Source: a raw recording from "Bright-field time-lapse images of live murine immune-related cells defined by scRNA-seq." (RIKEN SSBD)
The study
The depositors filmed single live mouse cells in bright field, then isolated each with an automated cell picker and profiled it by single-cell RNA sequencing, which gave its type. One set covers three cell lines (T cell, leukemia, hematopoietic progenitor), the other primary blood CD4+ T, CD8+ T and B cells.

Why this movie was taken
It is one of many recordings pairing a cell's live appearance with its sequencing-defined type; it was not chosen for any event. This cell was typed as the hematopoietic progenitor line; the three lines were imaged as a mixture (inferred from the file name). No treatment, stimulus or control is recorded; medium, temperature and substrate are unknown. Greyscale transmitted light, Nikon Ti2-E, 20x objective, one focal plane; brightness is optical contrast and depends on focus, not a reporter. Single panel, 30 frames, 1 min apart, 0 to 29 min. The 32 x 32 µm crop appears re-centred on the cell each frame (inferred), so travel cannot be read. Frames were enlarged 4x (0.08 µm per pixel as shown) with fixed contrast; none dropped or averaged.

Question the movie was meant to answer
No specific question is stated; what do this cell's outline, size and internal texture look like over 29 min, and do they change?

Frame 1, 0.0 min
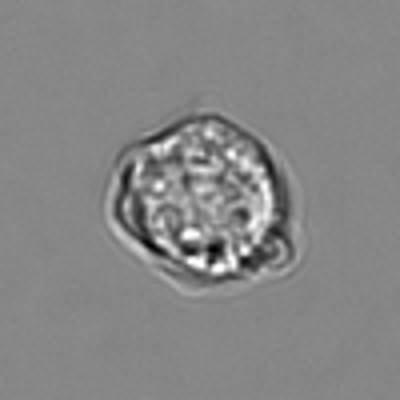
The system is one mouse hematopoietic progenitor-line cell, recorded as live and typed afterwards by its RNA. Cells like this usually grow loosely attached or in suspension. A thin actomyosin cortex under the membrane sets their shape, pulling inward against the pressure of the cytoplasm. In blood progenitors generally, a large nucleus fills much of the cell, with mitochondria, vesicles and granules packed around it. The recording applies no known stimulus; it asks how far outline, size and texture drift over half an hour in a cell whose transcriptional identity is known.

The cell starts out whole in outline but not as a smooth sphere. It is about 14 µm across, and its cortex is uneven: the outline is angular, with a shallow, clear bulge along one flank where membrane or thin cytoplasm extends beyond the granular body. A rounded protrusion 2–3 µm wide sits at the margin, with a small inner body set apart from a separate outer crescent. It is probably a bleb, though an attached vesicle or debris would look similar. Near it, strongly refracting bodies cluster at one side of the cytoplasm, possibly vacuoles, lipid droplets or dense granules. This asymmetry could mean a polarised cell with a rear, or stress; one frame cannot separate them.

No nuclear border is clear. The sharp edge shows the cell has not disintegrated, but a coarse, crisp texture does not prove a working membrane. This cell also has a much weaker bright surrounding fringe than other cells filmed in the same project, which could mean a different focal height or a less dense cytoplasm.

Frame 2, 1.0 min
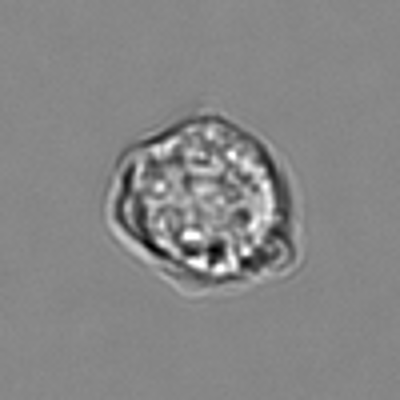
The cell barely changes over this minute, and the stillness reaches its interior. The angular outline and clear flank bulge hold, so the cortex shows no net contraction or spreading. The refracting bodies on one side, and even the small granules across the body, keep almost the same positions relative to one another.

In active blood cells generally, motor transport and active jostling of the cytoplasm shift small granules noticeably within a minute. Here the contents are probably held in a stiff, crowded or poorly energised cytoplasm, as in a cool, stressed or dying cell, though one interval cannot say which and movements that returned between frames would be missed.

The rounded protrusion also persists at the same size. In other cells a bleb typically retracts over one to two minutes [PMC4632591], so this slightly favours a stalled bleb, or an attached vesicle or debris. The continuous edge shows neither that the membrane is sealed nor that the cell is active.

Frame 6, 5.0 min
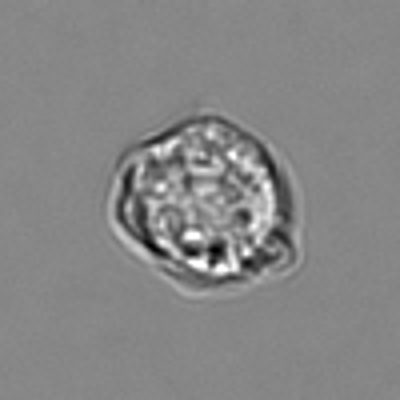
The body of the cell stays still for four more minutes, but the protrusion begins to change. The angular outline, the clear flank bulge, the refracting bodies and individual granules keep their arrangement at every one-minute sample, so the caution about movements that happened to return between frames carries less weight. Granules in a fluid cytoplasm would jostle even without motors, so these are probably caged in a crowded or gelled interior. In a T-cell line, depleting ATP reduces vesicle movement [PMC7514293], so low energy is one explanation; cold or death are others.

At 5 min the protrusion looks less like a separate ring: the upper part of its outer crescent fades, its small inner body lengthens and brightens, and the material between them darkens, while it stays nearly the same size. This could be cytoplasm or cortex filling a bleb, or an attached vesicle settling or turning. A crescent and inner body changing in depth could also contribute.

Other cells of this line in the same project, from other plates, reshape their whole outline within a minute. A generally cold stage or a normally quiet cell line therefore explains this stillness poorly, although conditions on this plate are unknown. The cell does not visibly swell or shrink, so there is no sign of bursting or progressive collapse.

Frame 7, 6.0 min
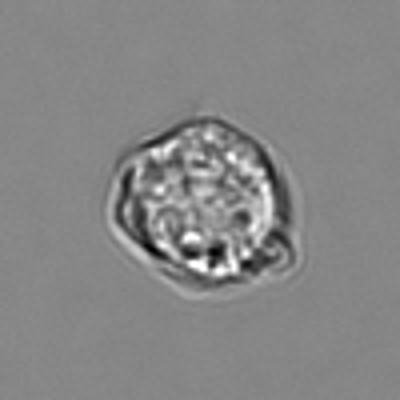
The cell remains still for another minute, with no resolvable change in outline, size or internal arrangement. Edge and contents sit lower together by about 0.16 µm, well within re-centring error, so this is not evidence of contraction. The protrusion keeps the less ring-like form it took on at 5 min, with its brighter inner body.

The cell does not visibly rotate in this minute, and re-centring would not hide that: the clear flank, refracting bodies and protrusion keep their orientation. A freely suspended cell would probably tumble, so this one is likely settled on or stuck to the substrate.

One caution about the caged-cytoplasm reading is that a progenitor's large nucleus may contribute much of the central texture, and chromatin moves little even in healthy cells. The refracting bodies near the margin are a better test if they lie in cytoplasm, and they too stay put. Low energy and death both remain possible, with cold less likely but not excluded.

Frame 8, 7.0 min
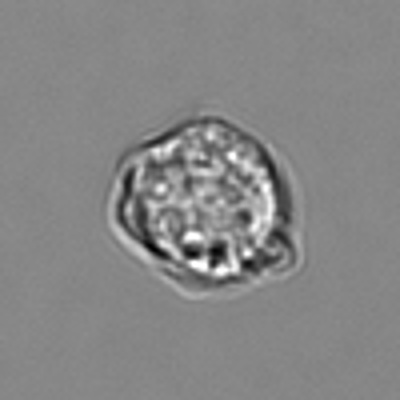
The body of the cell again holds its shape and internal layout. The angular cortex, clear flank and refracting bodies stay in place, so over seven minutes the main body has neither swollen nor shrunk. The protrusion continues its slow change: its outer crescent is fainter than a minute ago and its inner body slightly brighter, although it has not visibly withdrawn.

The small granule near the clear flank and the faint central texture differ by no more than they do between any two neighbouring minutes. They therefore give no evidence of transport, and too little to show granules jiggling in their cages.

"Still" is best read as no displacement of the main contents beyond about 0.3 µm. The cytoplasm may still permit smaller local movements, so the frames support caging more firmly than complete gelling. The changing protrusion shows that the margin is not frozen, but passive settling could do this as well as a working cortex, so low energy and death remain unseparated.

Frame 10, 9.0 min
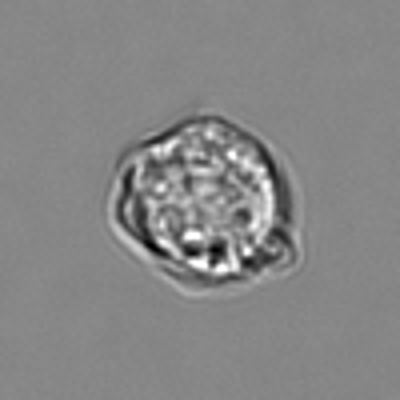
The body of the cell stays still for another two minutes while the protrusion goes on remodelling. The angular cortex, clear flank and refracting bodies keep their shape and spacing, and there is no swelling or shrinkage. In the protrusion the inner body brightens further, and the dark material around it now separates it more strongly from the fading outer crescent.

The change is gradual and keeps the same direction. A bleb in other cells typically draws back over one to two minutes [PMC4632591], so this is far slower than ordinary bleb retraction. A weak or poorly energised cortex could retract a bleb slowly, but an attached vesicle settling against the cell would also creep like this.

The flank granule and the internal dark spot vary only as much as they do from any minute to the next. They cannot tell us whether granules bob in cages or whether the cell is making ATP, and low energy and death remain unseparated.

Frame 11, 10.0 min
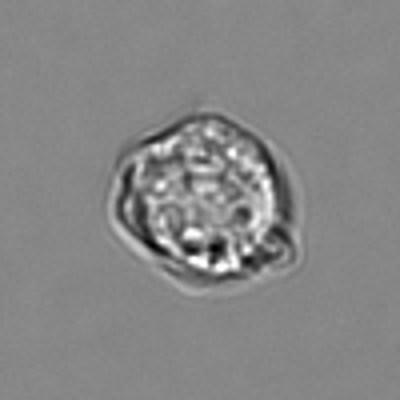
The cell remains still during this minute, with no resolvable further change in its cortex, protrusion or larger contents. The refracting bodies, flank granules and dark internal spot move together by about 0.14 µm, which fits re-centring rather than transport. The faint central texture varies only slightly and does not count as an event.

The persistent corners say something about mechanics. In a detached cell with a contractile, fluid-like cortex, tension would tend to smooth an angular outline within minutes. Here the angles and the clear flank bulge persist, so the shape is probably held by attachment to the substrate, a solid-like cortex, or both. A rigid cortex would suit low energy, cold or death, but attachment alone could preserve the outline in a living cell, so shape cannot decide between them.

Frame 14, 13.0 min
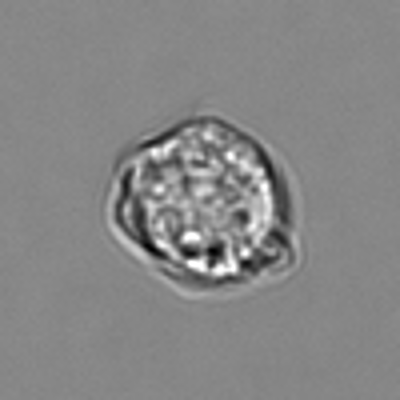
The cell stays still for three more minutes, holding its angular cortex and clear flank bulge, while its larger refracting bodies keep their spacing. The protrusion changes little in this interval but does not return to its starting form: its inner body remains bright within dark surroundings, so the earlier change was not a brief flicker. The common shift of edge and contents fits re-centring, not movement.

A small body at the base of the protrusion looks somewhat brighter without changing place. The dark internal spot varies no more than usual, so neither is evidence of transport.

The steady width also limits water movement. A 0.3 µm change in a 14 µm cell is about 2% of its diameter, or roughly 7% of volume if it swelled evenly, though a change in height would be missed. In other cells, failure of the sodium–potassium pump lets salt and water enter, but often over tens of minutes or longer. The steady width therefore argues against rapid swelling, yet does not exclude low energy, cold or early death.

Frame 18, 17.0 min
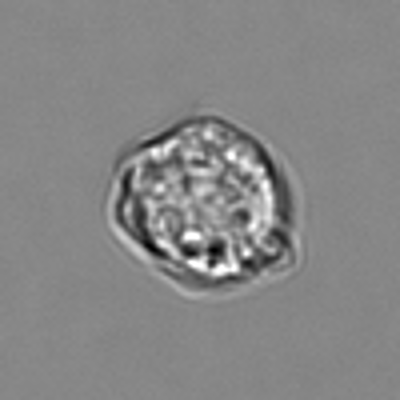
The main body stays still for four more minutes, but the protrusion clearly remodels. A dark rim now wraps around its bright inner body, which has become much more prominent, and the outer crescent has shrunk. The protrusion neither detaches nor swells. It is blending into the cell margin over many minutes, as a slowly recovering bleb or a settling attached vesicle might. The angular cortex and refracting bodies keep their arrangement, and the small body at the protrusion's base looks slightly weaker than at 13 min.

The manner of change narrows which kind of death is plausible. In apoptosis, caspases cleave the kinase ROCK1, and the resulting actomyosin contraction drives forceful blebbing and shrinkage [PMC8087448]. Neither vigorous blebbing nor shrinkage appears in 17 min, so an active execution phase is unlikely, though an earlier or already finished stage could look quiet. The cell later yielded RNA good enough to type, which argues against long-standing death with extensive RNA loss. An energy-poor living cell and a recently dead or dying one both remain possible, and one slow protrusion does not decide between them.

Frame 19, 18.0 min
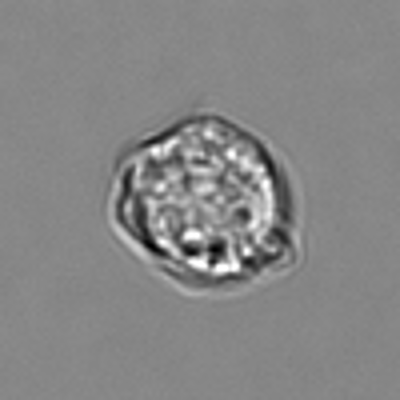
The cell holds its state for another minute. The angular cortex and clear flank bulge keep their shape, the large refracting bodies keep their spacing, and the protrusion keeps its dark rim and bright inner body without a further resolvable step. There is still no sign of contraction, swelling or transport.

This pause fits a slow drift better than a cycling bleb, because a bleb in active retraction would be expected to shorten visibly within a minute or two. The dark internal spot and the faint central texture differ no more than between other neighbouring minutes, so they do not report bobbing granules, growing vacuoles or the cell's energy state. An energy-poor living cell and a dying or recently dead one both remain possible.

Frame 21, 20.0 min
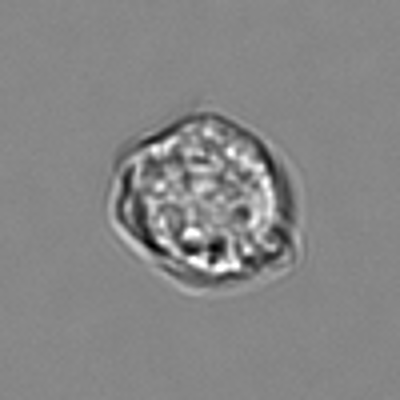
The cell's contents stay confined, but slow movements have by now added up at its margin. Compared with the start, the cell as a whole has turned by about 1°, and parts of the edge and clear flank have crept by about 0.2–0.5 µm, too slowly to notice from one minute to the next. The protrusion also advances in these two minutes: its dark rim is thicker and the outer crescent weaker. The small body at its base brightens at 19 min and weakens again at 20 min, a brief fluctuation within the longer trend.

The shared turn matters for the caging reading. Freely diffusing granules would spread apart as time passes, even without motors, whereas here the recognisable bodies largely keep their spacing and move with the cell. They are probably confined by a crowded or cross-linked cytoplasm, or tethered to something fixed. The slow turn suggests the cell is not rigidly glued down, but passive settling could cause it. Confinement does not reveal whether the cell is living and energy-poor, or dying.

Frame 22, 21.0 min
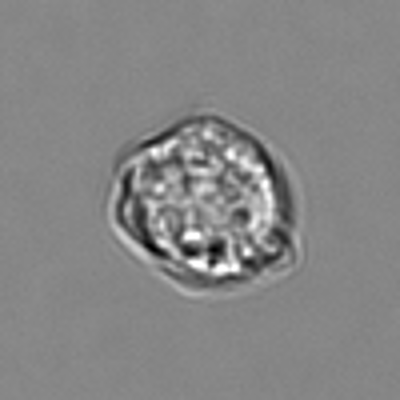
The cell stays still for another minute. Its angular cortex and clear flank bulge keep their shape, the refracting bodies hold their spacing, and the protrusion keeps its thick dark rim and bright inner body. Edge and contents sit lower together by about 0.17 µm, which fits re-centring rather than contraction or transport.

The small body at the base of the protrusion looks slightly brighter, while the dark internal spot and the bright cap on one large refracting body change no more than usual. Such small variations do not rise and fall together through the recording, so they give no clear sign either of focus changes or of granules bobbing. The confinement itself does not depend on them, because no body leaves its place. An energy-poor living cell and a dying or recently dead one both remain possible.

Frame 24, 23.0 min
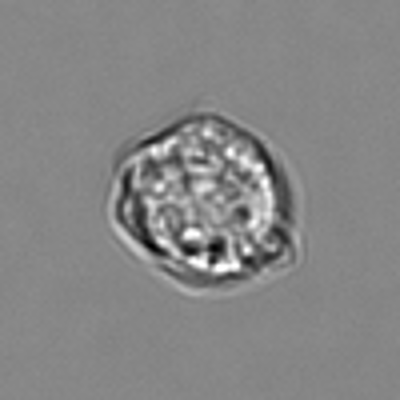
The cell stays still for two more minutes. Its angular cortex, clear flank bulge and reshaped protrusion hold their form, and edge and contents shift together by about 0.1 µm, which fits re-centring. The small body at the base of the protrusion is slightly weaker, too small a change to count as an event.

The persistence of the large refracting bodies bears on what they are. In other cells, vacuoles formed by fluid uptake often shrink, fuse or move inward over several minutes, but these bodies have not visibly merged, grown or disappeared in the frames followed so far. That slightly favours lipid droplets or dense granules. Stalled vacuoles remain possible, because an energy-poor cell, or one in early death, would also slow membrane traffic.

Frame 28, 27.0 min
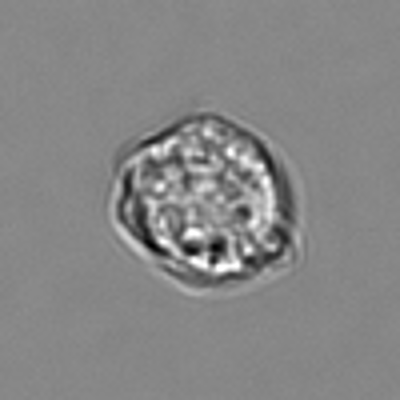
The main body stays still for four more minutes while the protrusion creeps on. Its inner body brightens again and the remaining outer crescent fades, leaving a dark-rimmed shoulder that merges with the cell margin. The angular cortex and clear flank bulge hold their general shape, and the large refracting bodies neither merge nor change spacing. The whole cell has now turned by a little over 1.5° since the start, another sign of slow, possibly passive settling.

The steady optical contrast adds evidence about the membrane. Contrast here depends on the cell being optically denser than the medium, largely because of its protein. When the membrane fails in other cells, soluble protein leaks out and the body usually fades. This cell's edge and interior show no progressive fading, so a large leak during these minutes is unlikely. Loss before filming is not excluded: the bright fringe around this cell is weaker than around other cells in the project, although a different focal height could explain that too. An energy-poor living cell and one already dying would both fit.

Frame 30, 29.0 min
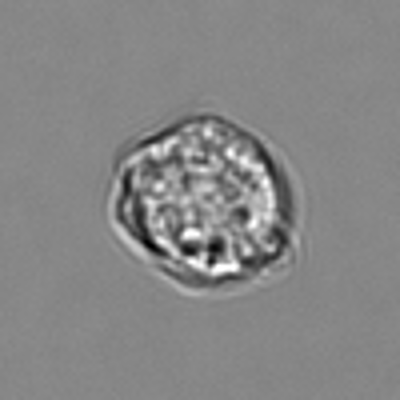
The cell ends with its contents confined but its margin altered. Over these last two minutes the angular edge, clear flank bulge and dark-rimmed shoulder left by the protrusion keep their form, and the large refracting bodies keep their spacing. The small body at the base of the protrusion dims at 29 min. The whole image changes a little in the same minute, so a small change in focus or tilt is more likely than an event in that body.

Across the frames followed, width and internal layout show no resolvable net change, and the cell neither rounds up nor furrows for division. Half an hour is short beside a typical progenitor cell cycle, so the lack of division says little. The outline does change locally: the ring-like protrusion has blended into the margin over about 25 min, while the cell has turned slightly. The lack of organelle transport probably reflects caged contents, and the slow margin could be a weak cortex at work or passive settling. An energy-poor living cell and a dying or recently dead one remain unseparated; a membrane-impermeant dye and a mitochondrial-potential dye could help distinguish them.

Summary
A progenitor cell's shape reflects membrane, actomyosin cortex, internal pressure and attachment, while motors and thermal motion stir its contents. In this cell the main body stayed almost still from 0 to 29 min: the angular cortex and clear flank bulge persisted, and the large refracting bodies and many smaller granules kept their spacing to about 0.3 µm. The contents are probably confined by crowded or cross-linked cytoplasm, though the nucleus may supply some of the fixed central texture.

The margin was not frozen. From about 5 min the protrusion slowly remodelled: a distinct ring with a separate inner body became, by 17–20 min, a bright inner body wrapped in a thick dark rim, and by 27–29 min a shoulder blended into the cell edge. Its tip drew in by no more than about half a micrometre. Meanwhile the whole cell turned by roughly 1.5°, and parts of the edge crept 0.2–0.5 µm. No division, obvious swelling or rupture appeared. Other cells of this line in the same project, from other plates, reshape their outline within a minute, so this cell is unusually quiet. That makes an individually energy-poor, dying or recently dead cell more likely than a generally cold stage, but the temperature of this plate is unknown.

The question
The movie answers the descriptive question clearly for the main body and partly for the margin. The cell is about 14 µm across, angular, richly granular, and carries strongly refracting bodies near one side. Its size and internal layout are nearly constant; most small changes in brightness are no larger than ordinary minute-to-minute variation. The outline changes locally as the protrusion loses its ring-like form. One focal plane cannot give volume. In three other progenitor-line movies the cells are far more active, so this stillness is not typical of that small sample, but the movie cannot say whether this cell is alive and resting or dying.

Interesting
1. The protrusion remodels over some 25 min beside a still body, whereas blebs in other cells typically retract in one to two minutes [PMC4632591]. This could be a bleb slowly regaining its cortex, or an attached vesicle settling, turning or merging. I am confident it changes, because the change is progressive, but unsure of the mechanism; a small depth change could contribute. Membrane dye plus labelled actin in z-stacks, with and without myosin inhibition, would separate these.

2. The contents stay confined for 29 min while the cell turns slightly as a unit. In a T-cell line, ATP depletion reduces vesicle movement [PMC7514293], so low energy is one explanation; cold, death or a naturally crowded cytoplasm are others. The cell's bright surrounding fringe is weaker than in other cells of the project, which could mean lost protein or only a different focal height. I am confident of the confinement at this resolution, not of its cause. A membrane-impermeant dye, a mitochondrial-potential dye and faster particle tracking would test it.

3. The large refracting bodies stay clustered on one side without visibly merging. They could be lipid droplets, dense granules or stalled vacuoles, and the clustering might mark residual polarity. I am confident they persist, but have little confidence in their identity. Neutral-lipid and acidic-compartment dyes, with a centrosome marker, would test both ideas.

